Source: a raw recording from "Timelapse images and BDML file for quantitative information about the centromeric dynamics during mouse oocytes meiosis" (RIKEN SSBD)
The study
The authors examine the SUMO pathway at centromeres during mouse oocyte meiosis, using live fluorescence imaging.

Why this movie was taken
It is one of four stage positions, one oocyte each, from a single confocal session with SUMO2ga, a SUMO2 mutant that cannot be conjugated to proteins. No conjugatable SUMO2 recording is included for comparison. Left: merge of chromatin (magenta) and SUMO2ga (dim green); right: SUMO2ga alone (grey). The labels are inferred to be H2B-mCherry and mNeonGreen-SUMO2ga; there is no kinetochore channel. The field is 30 x 30 µm, smaller than the cell, at 0.0853 µm per pixel. There are 15 frames from 0 to 131.7 min, 9.6 min apart except the last step (7.0 min). By appearance it starts at the germinal-vesicle stage and covers only early meiosis I; time since meiotic resumption was induced is unknown, and no stimulus is recorded. Each frame is a smoothed maximum projection of 10 planes 2.7 µm apart. Contrast is fixed, without bleach correction; the SUMO2ga black level exaggerates brightness differences, and fine mottling is probably noise. Frames are not registered, and whole-field jumps probably reflect microscope re-centring.

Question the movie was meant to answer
Where is non-conjugatable SUMO2 relative to the chromatin, and does its distribution change over the recording?

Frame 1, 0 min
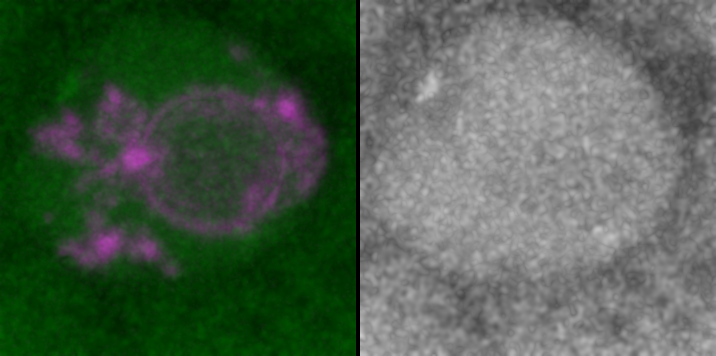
The cell is a fully grown mouse oocyte, apparently still in meiotic prophase I arrest with its germinal vesicle intact. When arrest lifts, Cdk1 activity normally rises, the nuclear envelope breaks down, and the paired homologues condense into bivalents that a spindle then gathers. SUMO2 normally attaches to target lysines through its C-terminal diglycine, altering which partners those proteins bind. SUMO2ga cannot form that bond, so it should report where free SUMO2 goes by diffusion, nuclear retention or non-covalent binding, and serve as a control for localisation that depends on conjugation.

H2B marks a chromatin shell around the large nucleolus, about 12 µm across, with dense clumps on its rim and elsewhere in the nucleus. The clumps are probably chromocentres, clustered pericentromeric heterochromatin. This resembles the surrounded-nucleolus state, which in other studies accompanies transcriptional silencing and meiotic competence.

SUMO2ga is modestly richer throughout the nucleus than in the cytoplasm, so the envelope still separates the two compartments. It outlines neither the shell nor the clumps, whereas antibody staining for SUMO in surrounded-nucleolus oocytes is strong along that heterochromatin rim [PMC9194678]; the rim pool probably depends on conjugation. The projection overlays nucleoplasm on the nucleolus, so whether SUMO2ga enters it is unresolved. One bright focus lies just outside the nucleus, with dim cytoplasm around it. That place fits a microtubule-organising centre (MTOC) docked at the envelope, or an aggregate of the probe, better than a nuclear body.

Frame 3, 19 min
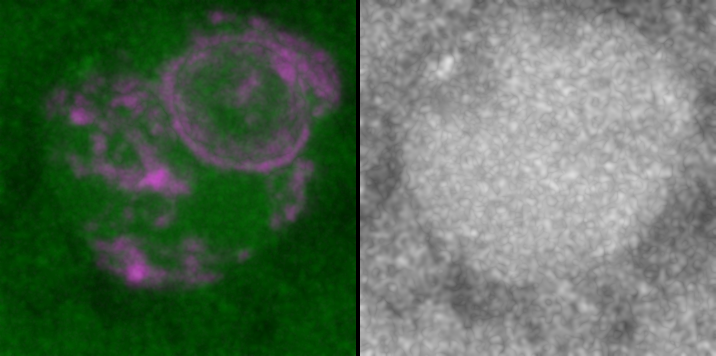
The germinal vesicle is still intact, and its contents have rearranged before any visible envelope breakdown. Mostly in the second half of the interval, the nucleolus and its H2B shell shifted several micrometres relative to the other chromatin clumps, ending against the nuclear edge. The nucleolus stays round and close to its earlier size, so it shows no sign of disassembly. Rotation of the nucleus, perhaps driven by the cytoskeleton, could explain much of this, as could the nucleolus moving within it.

Chromatin away from the nucleolus now looks more open and thread-like, with strands along the nuclear periphery. This may be early condensation, but a new viewing angle could also reveal such strands, and no separate bivalents are resolved.

SUMO2ga remains nuclear-enriched and does not follow the chromatin. It fills the chromatin-poor space beside the nucleolus as evenly as elsewhere, which supports a nucleoplasmic pool. The focus persists at the nuclear border, set in a shallow indentation of the envelope and matching no H2B clump. In other mouse oocytes MTOCs dock on the nuclear envelope, are drawn out along it by dynein before breakdown, and lie in envelope invaginations [PMC4501430], so an MTOC is now the likelier identity, though none is labelled and a cytoplasmic aggregate remains possible.

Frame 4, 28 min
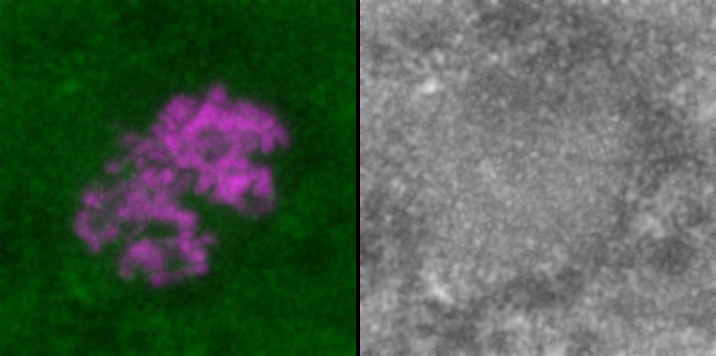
The germinal vesicle has broken down within this one interval, committing the oocyte to meiosis I. SUMO2ga has lost its nuclear enrichment and the sharp nuclear boundary is gone. The former nuclear area falls to about the cytoplasmic level while the surroundings change little, so a freely diffusing pool has probably leaked out and been diluted in the much larger cytoplasm; bleaching alone would not dim the nucleus selectively. A smoother patch remains there, perhaps because organelles have yet to enter.

The nucleolar shell has disappeared, implying that the nucleolus has disassembled. H2B chromatin has condensed into thicker, brighter masses and drawn in from about 25 to under 19 µm across, which makes early condensation a likelier reading of the strands at 19 min. Single bivalents are still unresolved. In human and pig oocytes actin cables and then microtubules gather chromosomes after breakdown, but that work describes no such cluster in mouse [PMC10014578], so shortening of the chromatin itself may account for part of the contraction here.

SUMO2ga does not outline the condensed chromatin. Two bright foci now flank it, about 17 µm apart and a few micrometres from the H2B: the earlier one and a second on the same side of the former nucleus. They do not depend on an intact nucleus, as expected of cytoplasmic MTOCs or aggregates.

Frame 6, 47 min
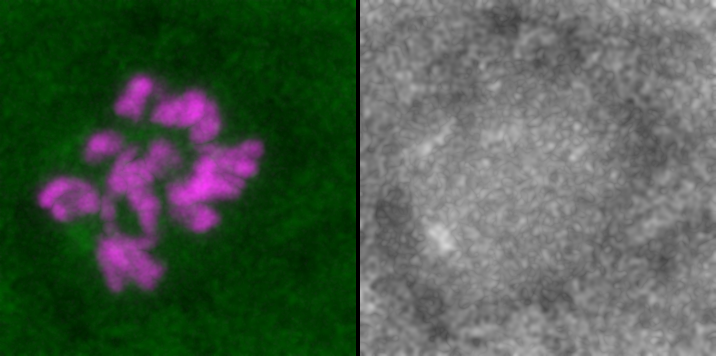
The oocyte is condensing its tangled chromatin into discrete chromosomes. By 38 min H2B marks thick threads and protruding arms; by 47 min these have become shorter, denser bodies separated by clear gaps. These are probably bivalents, single or clustered, since fewer bodies than the mouse's 20 bivalents can be distinguished. One at the edge forms a loop about 5 µm across, as homologues held by chiasmata can, though overlap could mimic it. Condensins and topoisomerase II are known to drive such compaction. The group still spans 18–19 µm, so inward gathering has paused while individual chromosomes shorten; no spindle or alignment is evident.

SUMO2ga still does not outline the chromosomes. It fills a smooth zone about 17 µm wide around them, narrower than the nucleus was, slightly above a darker, patchy rim, perhaps where organelles exclude the probe. Both foci persist, and the distance between them has shrunk to about 8 µm as they come to lie at one side of the group. The earlier one is now a faint streak, while the other is more prominent and sits between two chromosomes rather than on one. Stretching and approach to the chromosomes fit MTOCs, which in other mouse oocytes fragment after breakdown [PMC4501430] and move toward the chromosomes [PMC5051731]; aggregates remain possible without a label.

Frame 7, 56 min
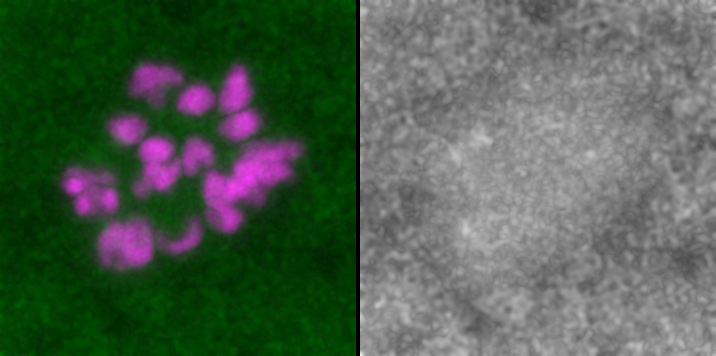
The oocyte is completing much of the separation of its condensed chromatin into individual chromosomes, some 28–37 min after breakdown; other mouse oocytes also individualise theirs in under an hour, a step that needs an apolar microtubule mass [PMC4501430]. H2B now marks about a dozen bodies, several of them compact and roughly 3 µm across, where longer masses and thin connecting strands lay at 47 min. Most are probably single bivalents, and the large mass at one side still hides several. The earlier loop now appears as lobes around a small gap, compatible with homologues joined by chiasmata, though overlap remains possible.

The group spans about 19 µm, so the chromosomes are shortening without drawing closer together. A chromatin-poor space has opened among them. In other mouse oocytes, early microtubule assembly pushes chromosomes outward, but some bodies remain central here, and resolution of tangles alone could open the gap.

SUMO2ga keeps its smooth, slightly brighter zone without outlining these sharper chromosomes. Both foci dim: the compact one stays between the same two bodies, and the streak reaches in among the chromosomes. Dispersal of an MTOC's material or a focal shift could explain the dimming.

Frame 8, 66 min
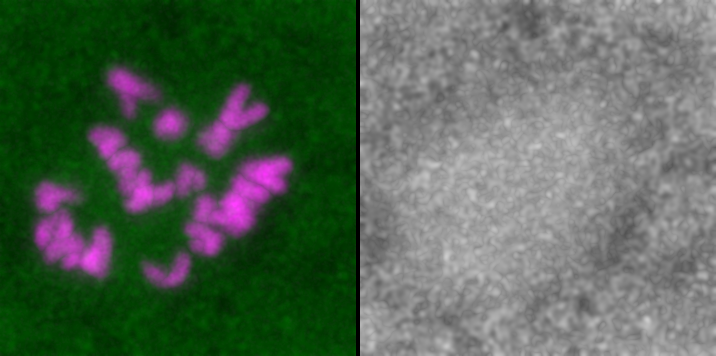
The bivalents are resolving into bodies with visible arms, while the group spreads and neighbours reposition into loose rows. H2B marks V- and Y-shaped chromosomes about 3 µm long where rounded masses lay at 56 min. Continued compaction and loss of entanglements could sharpen the arms, but turning in the projection could also expose them, so some of the earlier round bodies were probably chromosomes seen end-on or overlapping.

An outlying chromosome now abuts the central ones in a chain, and those at one edge form a curved row. The group widens from about 19 to nearly 22 µm, its largest expansion since breakdown, with clearer gaps between rows. That would fit chromosomes being pushed apart over a growing microtubule mass, as in other mouse oocytes, but no spindle is labelled and alignment is not evident.

SUMO2ga remains smooth through the chromosome region and traces neither arms nor their ends. Neither focus is distinct any longer. If they were MTOCs, fragmentation driven by the kinesin KIF11 after breakdown [PMC4501430] could have dispersed them; they may also have moved out of focus. They show no lasting centromere-like association.

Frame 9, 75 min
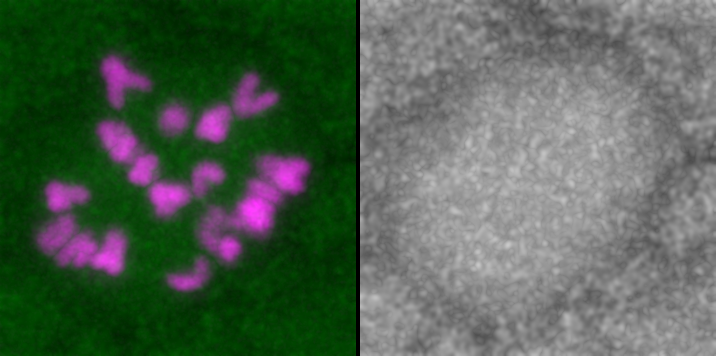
The bivalents are separating further and spreading apart. H2B now resolves roughly 15–17 bodies, close to the 20 expected, as the central chain breaks into distinct chromosomes and the mass at one edge loosens. Several V- and Y-shaped bodies persist, so their arms are probably real rather than chance overlaps. The group widens by another micrometre or so, to about 23 µm, with little sign of alignment. Outward pushing by a growing microtubule ball is now likelier, though unlabelled; the central bodies noted at 56 min do not argue against it, since chromosomes above or below a ball would project onto its middle.

SUMO2ga now fills a better-defined, smooth oval around the chromosomes, bounded by a darker rim. Organelles such as mitochondria and endoplasmic reticulum, which gather around the forming spindle in other mouse oocytes, probably exclude the probe from that rim. The oval could reflect available fluid volume or weak spindle-region retention. No chromosome or likely centromere position is outlined.

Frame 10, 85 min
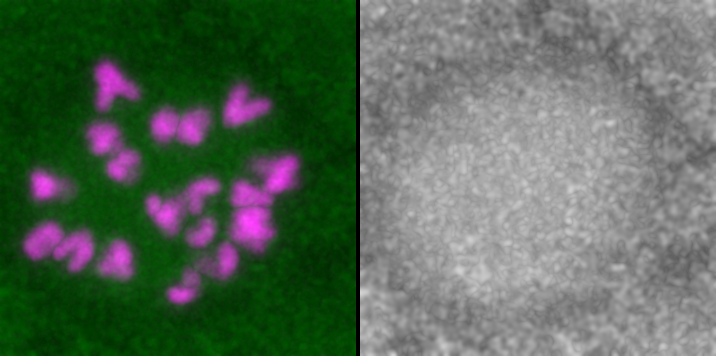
The oocyte is rearranging its bivalents within a group of nearly constant size, so the widening seen up to 75 min has slowed. H2B now distinguishes about 18 bodies, approaching the expected 20; the large mass at one edge probably hides the rest. The central chain has broken, its last member moving about 2 µm away from its neighbour, and an overlapping dim pair has come apart into two bodies.

Movement is not uniformly outward: two formerly separate bivalents now touch side by side, while others part. Microtubules moving chromosomes individually across a ball-like mass would fit, as in other mouse oocytes, but chromosomes shifting in depth could also look this way. The persistent V and Y shapes show that compaction has largely settled. No equatorial belt or plate is evident.

SUMO2ga keeps its smooth oval and darker rim. It ignores the rearranged chromosomes, as expected of a freely mobile pool rather than one bound to chromatin or centromeres.

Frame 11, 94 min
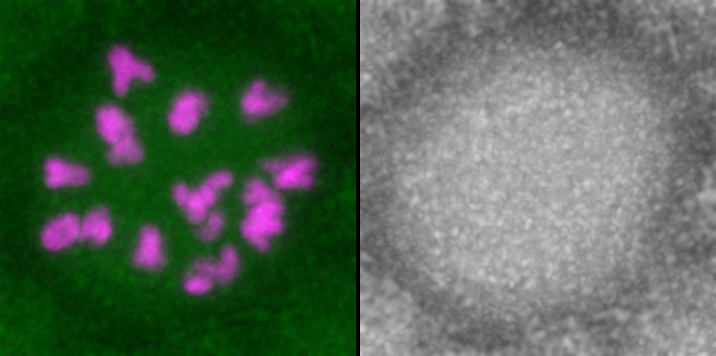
The oocyte keeps repositioning and turning its bivalents within a group of unchanged width, about 23 µm, after a small common shift that was probably re-centring. The pair that touched at 85 min now reads as one oval about 4 µm long instead of a 5 µm doublet, two neighbours overlap, and a pair of central bodies joins. Fewer bodies can be counted, but bivalents do not fuse; one is probably passing above another. A V-shaped bivalent appears shortened and a bent one blockier, as tumbling would produce. Prometaphase microtubules can move and turn chromosomes this way in other mouse oocytes. The chromosome-poor area persists, but no belt or plate is evident.

SUMO2ga's zone is now rounder and has widened from about 19–20 to 22–23 µm, close to the width of the former nucleus, and its dark rim is more continuous. Its excess over the outlying cytoplasm, lost at breakdown, is again about as large as in the intact nucleus. No envelope is left to hold the probe in, so a surrounding organelle layer that leaves more fluid volume inside is the likelier cause. In worm oocytes such volume exclusion concentrates even inert tubulin-sized proteins around the forming spindle [PMC11222656]. A change of focal position could also sharpen the rim. SUMO2ga still outlines no chromosome.

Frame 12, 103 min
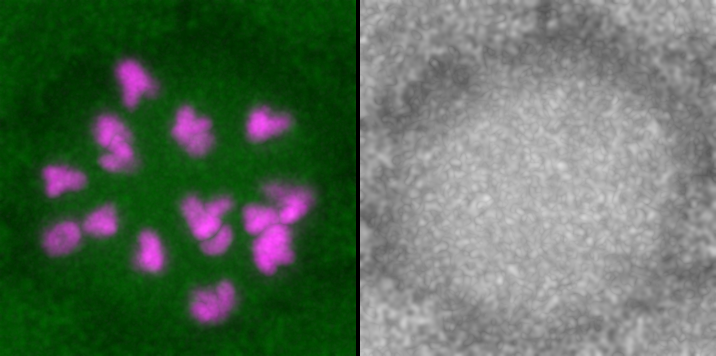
The oocyte is still repositioning its bivalents individually, with no belt or plate formed. Those on one flank and one at the lower edge moved about 2–3 µm, while most on the opposite flank moved only about 0.5 µm. Re-centring would shift all of them equally, so at least some of this motion is real, either a slight turn of the whole group or separate pulls. Growing, sliding microtubules and early chromosome attachments are probable drivers, but neither is labelled. The group remains about 23 µm wide, so one-sided crowding does not mean congression has begun.

On the mobile flank, an outlying bivalent and the dense mass beside it moved together by about 2.5–3 µm and stayed in contact, as neighbours carried by the same motion would; the mass now shows a cleft between two bodies. The smooth central oval has become lobed, as overlapping bivalents or one turning to expose its arms would look.

SUMO2ga's smooth zone still encloses the group, with the darker rim around it, so its extent seems set by the surrounding organelles or spindle region. It marks neither lobes nor contacts between bivalents, again giving no sign of chromosome binding.

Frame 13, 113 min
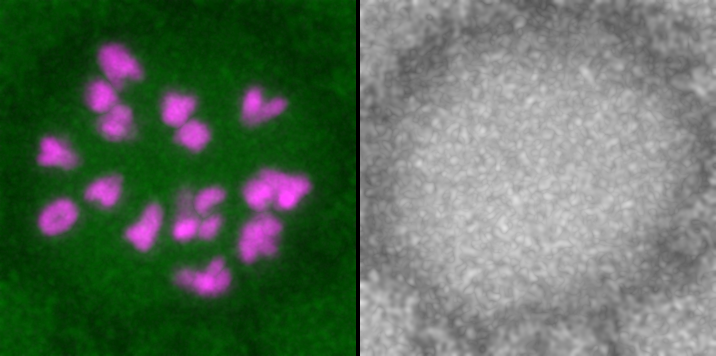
The oocyte is still turning and shuffling its bivalents without building a belt or plate. Almost all of them moved together by about 2 µm, probably re-centring, so only the relative motion is informative. The lobed central mass has resolved into two rounded bodies, each about 3 µm, touching at a narrow contact, which favours two overlapping bivalents over one turned bivalent.

Nearby, a V and its crescent-shaped neighbour now appear as several smaller lobes, one dim and probably out of focus. Tumbling arms would explain this better than homologues separating, since anaphase normally comes hours later. An outlying bivalent moves about 1 µm relative to the group to meet an adjacent pair, while the dense mass opens a clearer cleft. Contacts both form and break, as expected from individual pulls by microtubules, which are unlabelled. One bivalent keeps an oval with a dim centre, compatible with a ring held by two chiasmata.

SUMO2ga keeps its smooth zone and dark rim, tracing none of the newly exposed chromosome lobes.

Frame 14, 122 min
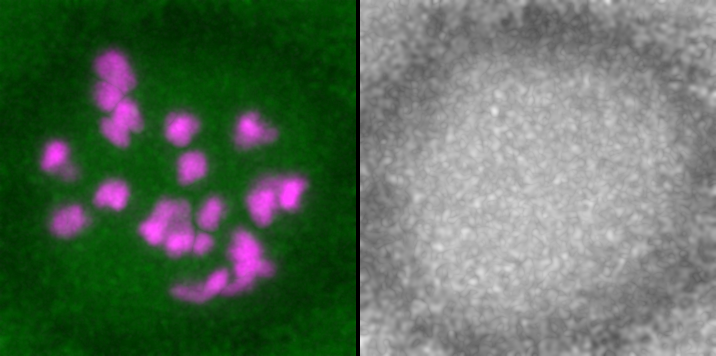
The oocyte is still exchanging neighbours among its bivalents, with no belt or plate. H2B shows the two rounded central bodies separating, their centres moving from about 2.5 to 3.4 µm apart, which supports two overlapping bivalents at 103 min. The lower member of the dense mass leaves its partner and joins the bottom body in a curved row along the edge. Because these moves run in different directions, re-centring cannot explain them; unlabelled microtubules pulling on individual chromosomes probably do. The row's curve would fit chromosomes lying on the surface of a ball-like spindle, seen edge-on.

A wedge-shaped bivalent has joined the multilobed cluster, whose dim lobe now reads as the stem of a larger body, favouring turning arms over homologue separation. The oval loses its dim centre, leaving the ring reading unresolved.

SUMO2ga's smooth zone keeps its width, about 23 µm, inside the dark rim, so the space around the bivalents holds steady while they change places within it. It still marks no chromosome, even where contacts form or break.

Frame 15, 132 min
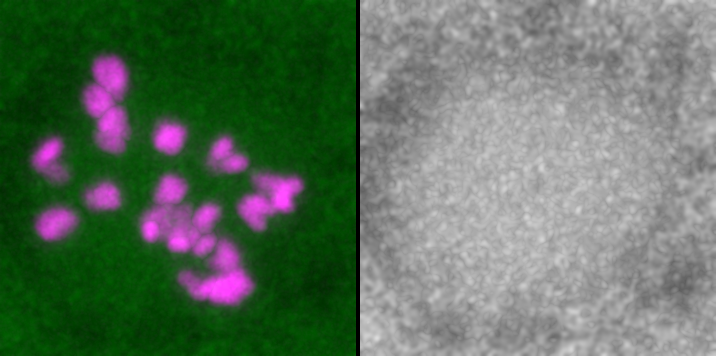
The oocyte is drawing several bivalents toward the middle and lower side of the group, although this last interval is only 7 min. Allowing for a small common shift, the upper central body moves about 2 µm onto the multilobed cluster and an outlying bivalent moves inward by slightly more. The outlier now shows a cleft between two lobes, probably exposed by turning. The thin curved row along the edge bunches into a thicker, brighter mass, as overlapping bivalents would. Microtubule pulls remain the likely cause. The group is still about 23 µm wide, so local gathering has not become a belt or plate 104–113 min after envelope breakdown. That is not late: in other mouse oocytes chromosomes begin congressing into a belt about 2 h after breakdown [PMC4501430].

SUMO2ga keeps its smooth zone, with a patchier and less dark rim, and marks no chromosome. Over the recording it was enriched in the nucleus, lost that enrichment at breakdown, then regained a similar excess over the cytoplasm in a zone around the bivalents, without visible chromatin accumulation. Accumulation around chromosomes as a region therefore does not need conjugation, whereas accumulation on them may. Without conjugatable SUMO2 or a kinetochore marker, this movie cannot prove that or exclude weak centromeric binding.

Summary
The mouse oocyte leaves prophase arrest by breaking down its germinal vesicle, condensing its chromatin into bivalents and then repositioning them. At 0 min H2B outlines a shell around the nucleolus and SUMO2ga is modestly enriched in the nucleus. The nucleolus and its shell shift to the nuclear edge by 19 min. Between 19 and 28 min the envelope breaks down, the shell disappears and SUMO2ga loses its enrichment, probably by diluting into the cytoplasm. Chromatin draws inward in the same interval and resolves into discrete bodies by 47–56 min, as expected from condensin and topoisomerase II activity. From 56 to 75 min the group widens from about 19 to 23 µm, probably pushed outward by a growing, unlabelled microtubule mass. From 85 min bivalents turn, meet and part individually while group width stays nearly constant. Some gather locally at 132 min, but no belt, plate or anaphase appears; a belt normally begins about 2 h after breakdown [PMC4501430], so this is on schedule. SUMO2ga occupies a smooth zone around the chromosomes that narrows to about 17 µm after breakdown, then widens with them to 23 µm and becomes enriched again.

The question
The movie answers this partly. SUMO2ga outlines no chromatin: neither the nucleolar shell and clumps at 0 min nor the bivalents at 56–132 min, where signal over the chromosomes differs from the gaps between them no more than chance; a chromosome-wide excess of about 2% should have shown. Its distribution does change: nuclear-enriched (0–19 min), level with the cytoplasm at 28 min, then a chromosome-containing zone whose excess over the outlying cytoplasm returns to about the nuclear value by 85–94 min. The two bright foci seen after breakdown fade by 66 min. This fits a mobile pool and is compatible with chromatin localisation requiring conjugation. In other mouse oocytes SUMO staining is strong on the nucleolar heterochromatin rim [PMC9194678], which SUMO2ga does not outline. No conjugatable SUMO2 was recorded here, there is no kinetochore marker, and the images are projected and noisy; in two sister oocytes a trace of extra signal (about 1% or less), possibly channel bleed-through, lies over the bivalents. Weak centromeric binding and the need for conjugation therefore remain untested.

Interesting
1. SUMO2ga re-accumulates around the bivalents with no envelope to hold it. The zone first shrinks with the chromatin, then expands with the chromosomes to the former nucleus's width. Organelles probably crowd the surrounding cytoplasm: in other mouse oocytes mitochondria gather around the forming spindle over 2–3 h [PMC6959240], and in worm oocytes volume exclusion concentrates inert proteins there [PMC11222656]. Confidence is moderate; two sister oocytes also narrow then widen their zones, but end with weaker rims. Imaging an inert fluorescent protein of similar size with mitochondrial and endoplasmic reticulum markers would separate fluid volume from SUMO-specific retention.

2. Bivalents exchange neighbours for about 45 min without forming a belt. They may be moving over a ball-like spindle before stable attachment. The individual motion is well supported; its cause is uncertain. Three-dimensional tracking with tubulin and kinetochore markers, with and without nocodazole, would test it.

3. A SUMO2ga focus sits in an indentation outside the nucleus; after breakdown two foci approach the chromosomes, one stretches into a streak, and both fade by 66 min. In a sister oocyte a similar patch at the nuclear edge draws out into an arc along the chromosomes and breaks up. This matches how MTOCs stretch and fragment [PMC4501430], so non-conjugatable SUMO2 may concentrate at MTOCs non-covalently; a probe aggregate is the main alternative, and endogenous PML bodies are absent from oocytes [PMC9194678]. Confidence is moderate for the position and fading, low for the identity. Co-imaging pericentrin or Cep192, and a SUMO2ga mutant unable to bind SUMO-interacting motifs, would test it.

